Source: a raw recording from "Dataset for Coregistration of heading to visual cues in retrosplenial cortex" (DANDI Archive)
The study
The authors ask how mouse retrosplenial cortex aligns the sense of heading with visual landmarks. Awake, head-fixed mice stand in an air-floated circular chamber with visual cues on its wall. A motor turns the chamber and the mouse walks along with the floor, so its heading relative to the cues changed while its head stayed still.

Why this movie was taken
It is one of many recordings, from several mice, of local neurons or incoming axons during rotation; this clip was not chosen for its content. Female mouse SKKS089 (TITL-GCaMP6s, Slc17a7-Cre) expresses GCaMP6s in excitatory neurons; cell bodies and neuropil are imaged by two-photon (920 nm) through a cranial window. There is one grayscale fluorescence panel, brighter when calcium rises as neurons fire. Pixels are 2.18 µm (field about 830 µm wide). The clip lasts 53.7 s in 180 frames, about 0.3 s apart, each averaging 3 raw frames, with 2x2 binning, light smoothing and fixed contrast, so brief events are blurred. Motion and bleaching are uncorrected. The chamber is still until 3.8 s, then turns at about 19 degrees/s from 3.9 s to the end; full turns are completed at 22.5 and 41.3 s. Lighting is not recorded.

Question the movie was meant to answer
Does the fluorescence of cells or neuropil vary with chamber rotation or heading, and if so, where and when?

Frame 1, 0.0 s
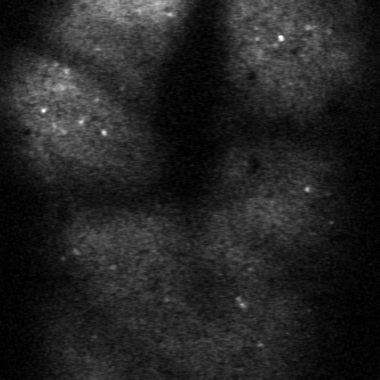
The retrosplenial cortex here is a sheet of excitatory neurons whose cell bodies sit in a dense felt of dendrites and axons, the neuropil. In other work, this area combines head-direction signals, which arise from vestibular and self-motion input, with visual landmark input, so that some cells fire at particular headings. When a neuron spikes, calcium enters through voltage-gated channels and GCaMP6s brightens, then decays over roughly a second or more, so each signal lags and smears the firing behind it. The coming rotation sweeps the cues past a fixed head while the mouse walks, so heading tuning should recur at the same phase of each turn, whereas a response to motion or arousal need not.

The mouse is now in its stationary baseline. Most neurons are indistinguishable from a dim, grainy neuropil, and only a few compact spots about 10-15 µm across, soma-sized, stand out, several clustered in one patch. One frame cannot tell whether these cells are firing or simply hold high resting calcium or much indicator. Broad dark bands divide the tissue, probably shadows of surface vessels whose blood absorbs and scatters light; the small dark holes are probably vessels cut in cross-section. Brightness differences between patches therefore partly reflect optical access and expression rather than activity.

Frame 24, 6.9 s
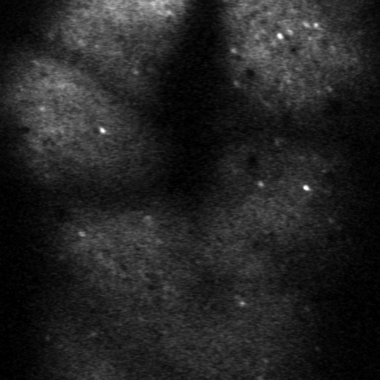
Individual neurons are firing on their own schedules, and several were already active before the chamber moved. In the left-hand patch, one cell brightened within about 1 s, while the mouse was still stationary. It stayed bright past rotation onset and is now dimming, which suggests sustained spiking rather than a single burst. A thin process, probably a dendrite, lit up beside it early on. Its neighbour faded, then brightened again by 4.5 s and faded once more. This settles the earlier doubt: at least these spots change with calcium and are not just cells with high resting signal.

After onset, a cell across the central vessel shadow became and stayed brighter, and by 6.9 s, about 57 degrees into the turn, several more spots stand out in the upper-right patch. These may be responses to movement, arousal or heading. However, vessels and cells have shifted together by several micrometres, probably because walking moves the brain, so a changed focal plane could have revealed some of these cells. Recurrence in later turns is needed to tell.

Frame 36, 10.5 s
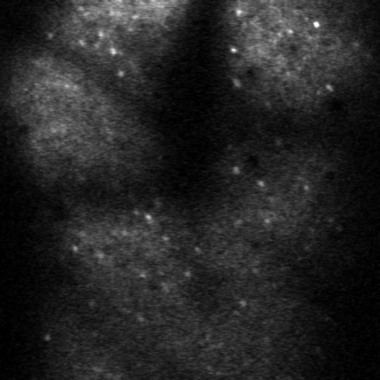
The active set of neurons turns over as the turn goes from about 57 to 125 degrees. In the left-hand patch, the cell that was already dimming keeps fading over about 3 s, a slow decline that fits tapering spiking plus GCaMP6s decay. A second cell there brightens by 7.5 s, holds until 9.3 s and then fades. Scattered cells in the lower-left patch also light by 7.5 s and weaken over the next second or so, as short bursts would. The neuropil joins in briefly, brightening by about 5-20% across the patches near 7.5 s, just after the small tissue shift, which suggests a weak shared response to movement or arousal.

From 9.9 s, many somata appear almost together in the upper-left strip, the lower-left patch and both right-hand patches. But the left-hand patch simultaneously loses its crisp dark grain and both bright cells, the long-active cell across the central vessel drops sharply within 0.6 s, fast for GCaMP6s, and the tissue sits about 6 µm away at 10.2 s. A focal shift as the mouse moves therefore probably explains most of this. At that moment the neuropil is close to its resting level; by 10.5 s it is only starting to rise. Heading tuning cannot yet be judged within this first turn.

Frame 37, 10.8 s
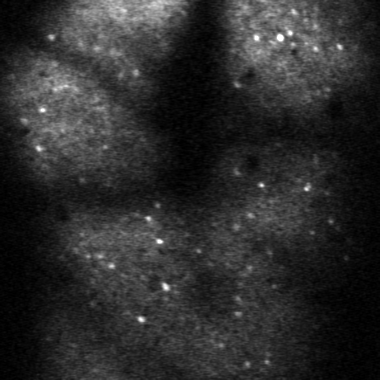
The imaged plane snaps back to its earlier depth, and at the same moment the whole field of neurons and neuropil becomes more active. In 0.3 s the left-hand patch regains its fine grain, two bright somata near its outer edge and a thin, probably dendritic process, while most of the sharp cells in the upper-left strip fade, faster than GCaMP6s should clear. The tissue moves back by about 3-5 µm in most places. That part of the change is refocusing, and it confirms that many somata seen from 9.9 s belonged to a displaced plane.

The neuropil, however, jumps to roughly 30-60% above its resting level in every patch. Displacement does not account for this, because the neuropil was near rest when the tissue was farthest away at 10.2 s. Axons and dendrites across the field have therefore probably filled with calcium together, and several lower-left cells that brighten sharply are probably firing too. Since the response arrives within about 0.6 s of the jolt, a movement- or arousal-linked drive is the simplest reading; in other work, walking bouts recruit a large fraction of dorsal cortical neurons, with or without depth correction [PMC11136495]. At about 131 degrees into the first turn, this says nothing yet about heading tuning.

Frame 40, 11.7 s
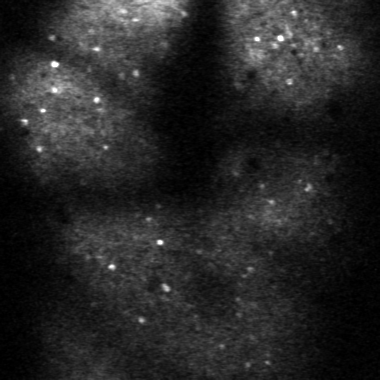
Several neurons in the left-hand patch have probably begun firing as part of a field-wide surge that peaks near 11.1 s. Two somata at the edges of the left-hand patch that bordered on invisible, plus a third that was already faint, brighten by 11.1 s. Another emerges from a diffuse bright area of neuropil by 11.4 s, and all four stay bright. The fine grain there is already back to its usual pattern and the tissue moves only about 2 µm, while an already bright soma among them barely changes, so refocusing explains this less well than it did at 10.8 s. Holding for at least 0.3-0.6 s fits GCaMP6s following a burst or continued spiking.

In the lower-left patch, three cells fade over about 0.9 s, as expected if spiking has slackened, while two stay bright.

The neuropil rises with them: it peaks at roughly 30-55% above rest in every patch at 11.1 s and has fallen to about 10-35% by 11.7 s, a pace that fits GCaMP6s decay after a short volley. This is therefore a shared event rather than only a few cells finding their preferred heading. If the left-hand cells are heading-tuned, near 140-150 degrees, they should light again around 30 s.

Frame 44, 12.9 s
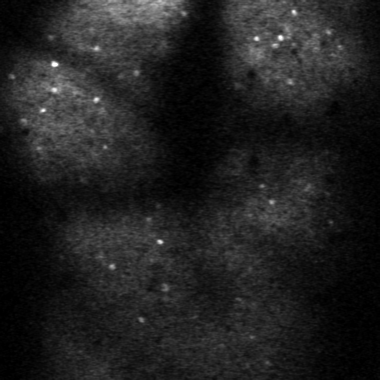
The shared surge is ending, and the active set in the left-hand patch is splitting: some neurons have probably stopped or slowed their spiking while neighbours keep going. A soma at the patch's outer edge and another toward its lower edge dim steadily from 11.7 to 12.9 s, a pace that fits GCaMP6s decay after a burst, whereas at least three others nearby remain bright. The split argues against bleaching or a uniform loss of focus.

Cells elsewhere also decline. In the lower-left patch, two of the bright cells fade, one of them to a faint ring, as cytoplasmic GCaMP6s around a dark nucleus would look, while another stays bright. A cell in the lower-right patch also dims. The fine grain keeps its pattern and the tissue moves only about 1-4 µm, so a depth change is unlikely to be the main cause.

The neuropil falls from about 10-35% above rest back to its resting level in all patches over the same second, so axons and dendrites quiet along with the somata. At about 171 degrees, staggered fading is compatible with heading-tuned cells leaving their preferred range, but it is explained as well by a common volley decaying at different rates in different cells.

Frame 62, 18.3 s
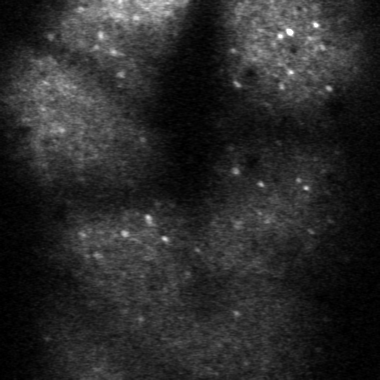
Neurons active near half a turn mostly fall quiet, and others probably begin firing before the imaged plane moves again. Between 12.9 and about 16 s, the bright somata in the left-hand and lower-left patches fade at different times, as expected from declining spiking plus GCaMP6s decay; one left-hand soma dips but is bright again by 17.4 s. In the lower-right patch, one cell rises from faint at 15.6 s to bright at 16.8 s, and a neighbour about 100 µm away follows by 17.4 s, while a pair in the upper-right patch also brightens. Nearby vessel holes barely move, favouring real firing, though both lower-right cells were also lit earlier in this turn. If heading-tuned (about 220-260 degrees), they should recur near 34-36 s.

At 18.0 s the brain is displaced by about 6 µm, the left-hand patch loses its dark grain and last bright soma, and somata emerge across the upper-left strip, lower-left and right-hand patches, repeating the 10.2 s pattern with many of the same cells. By 18.3 s, with the plane partly back, the neuropil has jumped to about 25-40% above rest in every patch. As at 10.8 s, the jolt comes first and the brightening follows, so a movement- or arousal-linked surge of activity is probably starting.

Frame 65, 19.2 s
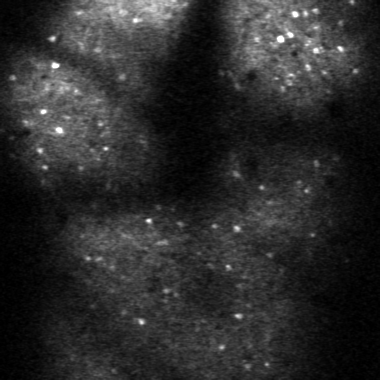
The imaged plane settles back to its earlier depth while a field-wide surge of activity is under way. By 18.6 s the left-hand patch regains its grain and several faint somata, while two cells in the upper-left strip and one in the lower-left patch largely vanish within 0.3-0.6 s, too fast for GCaMP6s decay. Vessel holes also move by several micrometres, so part of the mass appearance at 18.3 s was displacement.

The left-hand somata then diverge. One at the upper edge and two deeper in the patch keep brightening through 19.2 s, after the grain has returned, whereas two near the lower edge, visible by 18.6 s, change less. Uneven growth favours spiking in the first three. More cells also brighten in the upper-right patch and lower half.

The neuropil shares in this: it stands roughly 25-55% above rest in every patch from 18.6 to 19.2 s, although the brain is no longer displaced. Axons, dendrites and somata are therefore probably active together, as they were near 11 s, and a response to movement or arousal fits better than refocusing. If the three left-hand cells are heading-tuned, near 280-295 degrees, they should recur around 37-38 s.

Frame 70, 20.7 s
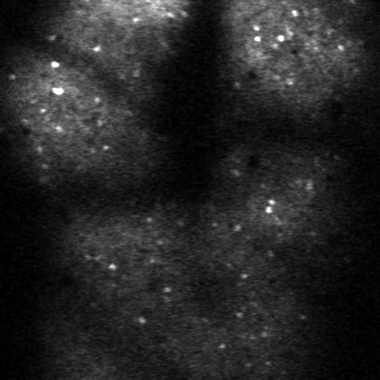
A new set of neurons joins the surge across several patches as the first recruits quiet. In the left-hand patch, a compact double-lobed source, probably two touching somata, emerges from diffusely brighter neuropil at 19.5 s, is bright by 19.8 s and holds. Around the same time an upper-left-strip cell and a lower-left cell brighten. Two adjacent lower-right somata climb from faint at 19.5 s to bright by 20.1-20.4 s, while two cells at the inner edge of the upper-right patch rise at different times.

Meanwhile, the two deeper left-hand somata that had been brightening fade over about 1 s, as expected from reduced spiking and GCaMP6s decay, but the upper-edge soma stays bright. The tissue shifts little, and neighbouring cells change in opposite directions, favouring real firing over another focal jump. Cells are thus recruited in sequence within the surge, some about 1 s later than others.

The neuropil is still roughly 25-50% above rest at 19.8 s in every patch and falls to about 5-25% by 20.7 s, so the shared drive lasts some 2 s, longer than the first one near 11 s. If heading-tuned, near 305-320 degrees, the newcomers should recur around 38-39.5 s.

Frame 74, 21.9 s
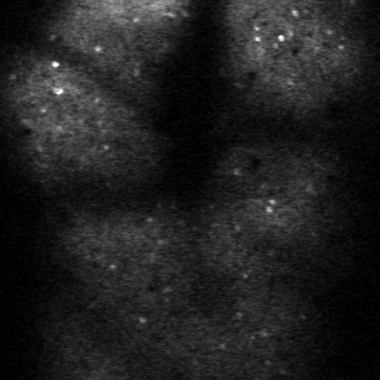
Many of the neurons active near the end of this first turn wind down together as the field-wide surge ends, with a few holding on. In the left-hand patch, the deeper somata fade into the neuropil between 20.7 and 21.9 s and the double-lobed source weakens unevenly, mostly in its smaller lobe, while the upper-edge soma stays bright. That difference fits two touching cells. The lower-right pair dims stepwise from about 21.3 s, and the lower-left cell also fades, at a pace compatible with slackening spiking plus GCaMP6s decay. In the upper-right patch, one central soma persists and a cell farther out becomes slightly clearer as others dim.

The neuropil falls over the same second, from about 5-25% above rest to its resting level in every patch, while the tissue stays within about 1 µm and its fine grain keeps its pattern. So broad a decline is therefore better explained by a shared drive switching off than by a depth change. At about 325-348 degrees, heading-tuned cells should repeat this decline around 39.5-40.7 s.

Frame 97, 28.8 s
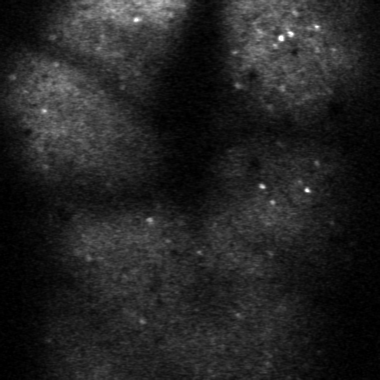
The population hands over from neurons active near the end of the first turn to a partly new set during about 6 s without a strong surge. In the left-hand patch, the upper-edge soma and double-lobed source fade between 21.9 and 25.2 s, fitting reduced spiking plus GCaMP6s decay. A deeper soma brightens by 22.5 s and peaks at 26.1-26.4 s, when a thin process, probably its dendrite, extends from it; it then dims.

The lower-right touching pair recovers by 22.5-22.8 s and stays visible to 26.4 s, so its dimming at 21.9 s was no lasting shutdown. Activity spanning roughly 120-140 degrees would be broad for heading tuning. A third cell nearby, lit by 22.5 s, persists throughout. The neuropil shows only small rises of about 10-15%.

By 28.8 s somata reappear in the upper-right, lower-right and lower-left patches while the left-hand soma weakens. The tissue has moved only about 1 µm and the left-hand grain is nearly intact, so this is not yet the abrupt displacement seen at 10.2 or 18.0 s. Many of these cells also lit at about 17 s, just before that jolt, although the heading then was near 250 degrees rather than 120. They may fire as the mouse prepares or begins to move, or be revealed by a slow tilt of the brain; neither reading is heading tuning.

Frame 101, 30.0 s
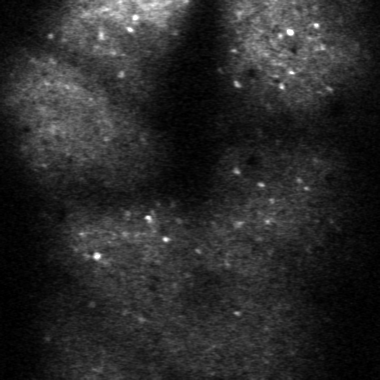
The imaged plane makes a rapid excursion, and a field-wide surge of activity begins as it returns. Lower-right somata bright at 28.8 s almost vanish at 29.4 s, when the tissue is about 6 µm away and the left-hand patch loses its grain, then return dimmer in nearly the same places by 29.7 s. An upper-right soma disappears and returns likewise, while other cells in the upper-left strip and upper-right patch show up at 29.4 s, many of them the same cells exposed at 10.2 and 18.0 s. GCaMP6s cannot clear and refill that fast, so this part is displacement.

As the plane settles, lower-left somata, faint at 29.7 s, become bright by 30.0 s, and a fourth cell, in the lower-right patch, holds from 29.7 s. The neuropil was near rest at 29.4 s but reaches roughly 10-25% above it at 29.7 s and 25-45% at 30.0 s in every patch. This is the third time a jolt has been followed within a second by shared brightening, so the lower-left cells are probably firing as part of a movement- or arousal-linked surge.

At about 144 degrees, the left-hand cells predicted from 11.7 s have not lit again. That patch is still not fully back in focus, so their absence is weak evidence.

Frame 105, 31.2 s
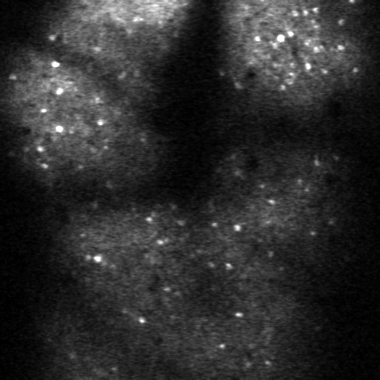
The surge continues while the left-hand patch comes back to its earlier depth, so refocusing and firing add together. Its dark grain sharpens while somata, barely traceable at 30.3-30.6 s, turn compact and bright at 30.9-31.2 s across its whole extent. In the same period upper-left-strip cells fade, two within about 0.3 s, too fast for GCaMP6s decay, and vessel holes drift about 3-5 µm.

One left-hand soma appears only at 31.2 s, from diffusely bright neuropil, after its neighbours had already sharpened, which makes it a better candidate for a burst. In the upper-right patch, one soma brightens by 30.6 s while an adjacent one later dims; differing activity or depth could explain that.

The neuropil stays roughly 25-45% above rest in every patch from 30.0 to 31.2 s, so axons and dendrites are active across the field. The cells lit now are largely those of the surge at 19.5 s, in similar proportions, although that surge came near 295 degrees and this one near 165. The left-hand somata do light within about 20 degrees of their first-turn heading, but their recruitment follows the surge rather than the heading.

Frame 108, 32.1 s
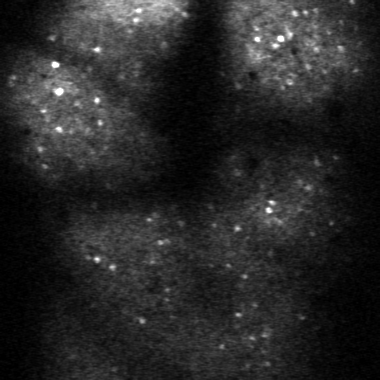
Active neurons turn over cell by cell as the surge passes its peak, with some probably starting to fire beside others that are quieting. In the lower-right patch, a soma absent as a compact spot at 31.2 s shows by 31.8 s and is bright by 32.1 s, directly beside a cell that stays bright. In the left-hand patch, an inner-edge soma brightens by 31.5 s and holds, and another strengthens, while at least two deeper cells dim. A lower-left cell likewise emerges over about 0.6-0.9 s as its bright neighbour fades. Opposite changes in close neighbours, with the tissue shifting little, favour real spiking and GCaMP6s decay over a focal jump.

In the upper-right patch, many outer somata fade while an inner one brightens and one stays bright. The neuropil is still about 25-45% above rest at 31.8 s and falls to about 10-30% by 32.1 s.

The lower-right pair is the touching pair that lit at 19.8-20.4 s, near 305-320 degrees, about 1.5-2 s into that surge. Here it lights at about 175-184 degrees, again about 2 s into a surge. Shared timing with the surge, at headings more than 120 degrees apart, argues that these cells are late recruits rather than sharply heading-tuned.

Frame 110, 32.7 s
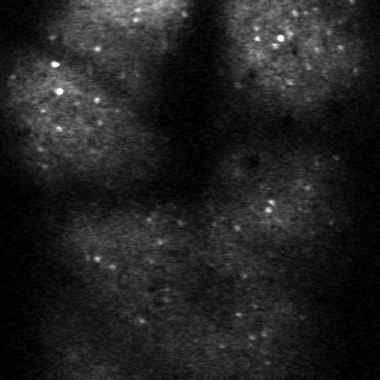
Many neurons wind down together as the surge ends, with a few still firing. In the left-hand patch, the outer and lower somata and one at the inner edge dim over 0.6 s, while the upper-edge soma and the inner-edge cell above the fading one stay bright and the large deeper soma stays nearly as bright. In the lower-right pair, one soma dims while its touching neighbour nearly holds. One of two adjacent lower-left somata fades more than the other, and most outer upper-right cells weaken around one that persists.

Stepwise partial dimming suits GCaMP6s decay after spiking slackens. The neuropil falls in parallel, from about 10-30% above rest to its resting level in every patch, while the tissue stays within about 1 µm and its fine grain keeps its pattern, so loss of focus is unlikely to be the main cause.

At about 184-195 degrees, this loosely parallels the staggered fading from 141-171 degrees in the first turn, but both follow the end of a surge, so one repeat does not establish heading tuning.

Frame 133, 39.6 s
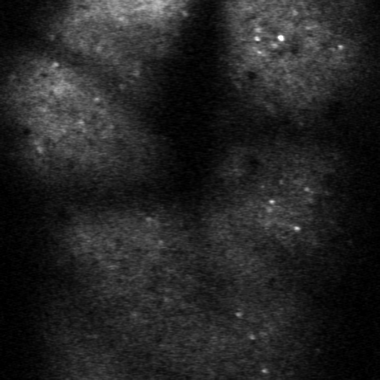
The neurons of the last surge fall quiet one by one, and a smaller surge follows near 37.5 s. The deeper left-hand soma fades by 35.1 s and the upper-edge one by 36.0 s; the lower-left pair weakens by 33.9 s. This staggered decline, resembling the first turn's, fits slackening spiking plus GCaMP6s decay.

At about 37 s the tissue shifts by nearly 4 µm and scattered lower-right and upper-right somata appear together. The neuropil rises to about 15-30% above rest in every patch by 37.5 s, and at 37.8 s the upper-edge, inner-edge and large left-hand somata brighten again before weakening over about 1-2 s. This is another jolt followed by shared activity, weaker than those near 11, 19 and 31 s.

The upper-right inner-edge cell remains visible to 39.6 s. By then another lower-right soma, faint at 38.4 s, is bright as the lower cell of the neighbouring touching pair fades; opposite changes favour real firing.

The left-hand response near 290 degrees falls in the range predicted from 19.2-20.7 s, but it is brief, follows a jolt, and omits one of the three predicted cells, which stays dim. The touching pair had stayed lit since 32 s, over about 120 degrees, which is not sharp tuning.

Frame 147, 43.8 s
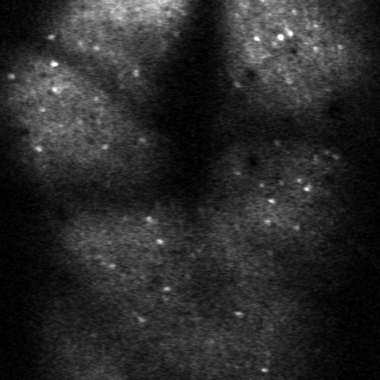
Neurons in most patches light briefly, quiet, then reappear together after another depth excursion. At 40.2 s, left-hand somata, an upper-left-strip cell and lower-left cells brighten modestly and the neuropil rises by about 15-25% everywhere, with almost no tissue shift; all weaken by 41.1-41.7 s, a pace compatible with GCaMP6s decay. Such a rise with the tissue nearly still is hard to blame on focus.

In the lower-right patch, one soma brightens by 40.2 s and stays bright as a lower neighbour fades, favouring real firing. A long-active upper-right soma persists and gains a bright neighbour by 43.2 s.

At 43.2-43.5 s the tissue moves by about 6 µm and the left-hand patch loses much of its grain and its somata. At 43.8 s they return while cells brighten in every patch, and the neuropil climbs to about 25-40% above rest. Refocusing explains the return of the grain, but the neuropil rise points to another movement- or arousal-linked surge. It comes near 45 degrees, whereas the others followed jolts near 120, 270 and 130 degrees, so neither the excursions nor the surges are locked to one heading.

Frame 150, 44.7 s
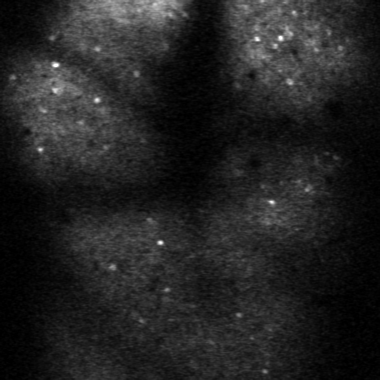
The shared brightening of 43.8 s is breaking up: many neurons dim while a few probably keep firing or start to. In the left-hand patch, an inner-edge soma jumps from faint to bright by 44.1 s and stays bright, the upper-edge soma holds, and two cells nearer the central vessel shadow fade over about 0.9 s. In the lower-right patch, several somata weaken around one that stays bright. One lower-left cell likewise persists as another dims. In the upper-right patch, one of two neighbouring bright cells dims markedly by 44.4 s while a lower soma rises at 44.1 s and holds.

Opposite changes with only 2-3 µm of sideways shift and a steady grain favour spiking and GCaMP6s decay. The neuropil falls from about 25-40% above rest at 43.8 s to 2-11% at 44.7 s in every patch, so the shared drive lasted about a second.

The cells lit in this surge, including the left-hand upper-edge and inner-edge somata and the persistent lower-left cell, are largely those of the surge near 11 s. That one came near 140 degrees and this one near 50, so the same neurons answer similar events at quite different headings.

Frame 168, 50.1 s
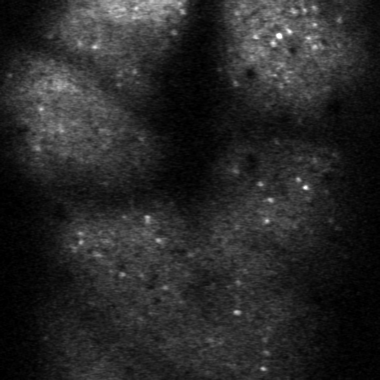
Many neurons wind down while a few keep firing or start to, and then a new jolt and surge begin. Left-hand somata, two upper-left-strip cells and a lower-left cell fade mostly between 45.6 and 47.4 s, a pace compatible with slackening spiking plus GCaMP6s decay, with the neuropil at rest. A central upper-right soma stays bright throughout. In the lower-right patch, the long-bright soma declines as a neighbour brightens by 48.3 s and holds, favouring real firing.

By 49.2 s a few upper-right somata appear. At 49.8-50.1 s many more emerge there, in the lower patches and in the upper-left strip, while the left-hand grain softens and tissue sits about 5-7 µm from its 44.7 s position. Displacement contributes, but the neuropil rises to about 20-30% above rest in every patch at 50.1 s, so a movement- or arousal-linked surge is probably under way as well.

The population is sparse near 120 degrees (about 47.5 s), although jolts came near that heading in both earlier turns, so displacement is not reliably locked to rotation. Left-hand cells also fail to recur clearly at 140-167 degrees, weakening their heading tuning.

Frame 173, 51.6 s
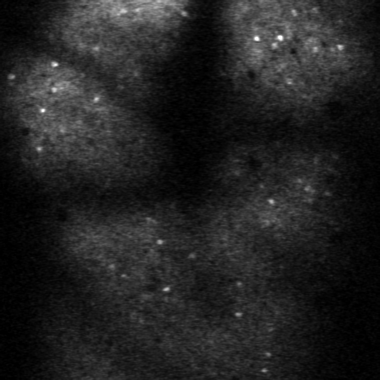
The left-hand patch returns to focus with some of its neurons firing, as the surge of 50.1 s peaks and breaks up. Two left-hand somata already visible brighten by 50.4-50.7 s, while others emerge, including the upper-edge soma, which is bright only by 51.0 s and holds. An upper-left-strip cell and a lower-left outer-edge pair largely fade within 0.3-0.6 s, fast for GCaMP6s decay.

Elsewhere, changes diverge. Two upper-right somata brighten by 50.7 s and stay bright; a lower one peaks near 51.0 s, then fades like a brief burst. A lower-left cell jumps by 50.4 s and persists. Two lower-right somata decline beside one that outlasts them. The 4-5 µm return shift leaves room for both spiking and refocusing.

The neuropil is about 25-40% above rest in every patch at 50.4 s and back near rest by 51.6 s, so axons and dendrites shared in the event. The cells lit are largely those of the surge at 44 s, although the heading is now 174-190 degrees rather than about 50. Left-hand somata thus light later in this turn than in either earlier one, each time with a surge, so sharp heading tuning remains unsupported.

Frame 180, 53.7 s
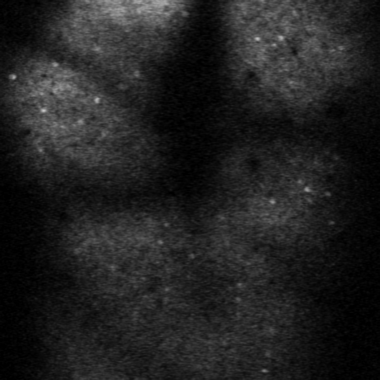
The shared activity of 50-51 s winds down unevenly, and a last, small event follows before the clip ends. In the left-hand patch, the upper-edge soma dims by 52.2 s, and a deeper one merges into the neuropil by about 53.1 s. Another stays bright until 53.1 s, then fades. The inner-edge soma instead dips at 52.2 s, recovers by 52.8 s and holds, while the outer-edge soma brightens. The two bright upper-right somata decline over about 2 s, a pace fitting GCaMP6s decay, whereas a lower-left cell drops within 0.6 s, suspiciously fast.

In the lower-right patch, one of the two somata that dimmed at 51.6 s rises by 52.8 s as its long-bright neighbour weakens. Tissue shift is only about 1 µm and the grain is steady, so these opposite changes are probably real spiking.

The neuropil rises by about 10-15% in every patch at 52.8-53.1 s and is back at rest by 53.7 s: a weak shared event without any displacement. The lower-right rise, near 210-220 degrees, loosely matches one in the first turn, but that cell was also lit at many other headings, so heading tuning is not established.

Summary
Retrosplenial excitatory neurons fire in sparse, shifting sets within a dense neuropil, and several times most of the field is recruited together. Spikes admit calcium, GCaMP6s brightens quickly, then fades over a second or more. Some cells were already changing before rotation began at 3.9 s. Neuropil in every patch then rose by roughly 25-55% near 11.1, 18.6-19.8, 30-31.8, 43.8 and 50.4 s, and by about 5-30% near 7.5, 37.5, 40.2 and 52.8 s, each time with many somata. The five large rises each began within about a second of a brain displacement of roughly 6 µm (10.2, 18.0, 29.4, 43.5 and 49.8-50.1 s). During the three clearest excursions the neuropil was still near rest, and it stayed bright after the plane returned, so displacement alone cannot explain it. Cells that appeared or vanished within 0.3 s during an excursion were mostly refocused; cells that rose afterwards and decayed over 1-2 s probably fired. Movement or arousal is the likely common cause, though neither was recorded; in other work walking bouts recruit many dorsal cortical neurons even with depth correction [PMC11136495].

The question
Fluorescence varies strongly in time, but this clip shows no dependable variation with heading. The same ensembles recur at different headings: cell patterns at 19.5 and 31.2 s (about 295 and 165 degrees) correlate at 0.84, and those at 44 and 50.9 s (about 50 and 182 degrees) at 0.78, whereas nine same-heading comparisons between turns gave 0.0-0.47. Only 9 of 221 bright spots repeated best at the true heading between the first two turns, as expected by chance. The touching lower-right pair lit near 305-320 degrees in the first turn and 175-184 in the second, each time about 2 s into a surge. Neuropil did not rise at rotation onset; it fell slightly over the next 2 s, possibly by bleaching. Rotation itself cannot be isolated, because the baseline lasts 3.8 s and the chamber never stops again. Fewer than three turns cannot exclude tuning in a minority of cells; elsewhere about 12% of mouse retrosplenial units were heading-tuned [PMC10932540].

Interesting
1. Jolts precede field-wide surges, at irregular headings (roughly 40, 120, 130, 165 and 270 degrees). The mouse probably made a vigorous step or posture change that moved the brain and also drove or aroused the cortex. Apparent brightness changes from blood flow at locomotion onset average only about 1% in GFP-labelled visual cortex [PMC12119086], far smaller than here. Another recording of this mouse also shows its largest excursions followed by neuropil rises. Confidence is high for a shared rise, moderate for movement or arousal. Test: co-image a static red label and track gait, whisking and pupil.

2. Surges recruit cells in order: the touching lower-right pair and a left-hand double source light about 1-2 s after onset, at 19.8-20.4 s and again at 31.2-32.1 s. They may receive a slower input, or respond to sustained walking. Confidence is moderate. Test: align many surges to movement onset.

3. A central upper-right soma is bright at widely different headings (0, 12.9, 28.8, 39.6 and 44-51 s), but lost most of its brightness between 0 and 3.9 s and faded after 51 s. It probably fires often rather than simply holding excess indicator. Confidence that it is not sharply tuned is moderate. Test: record it over many turns and in darkness.

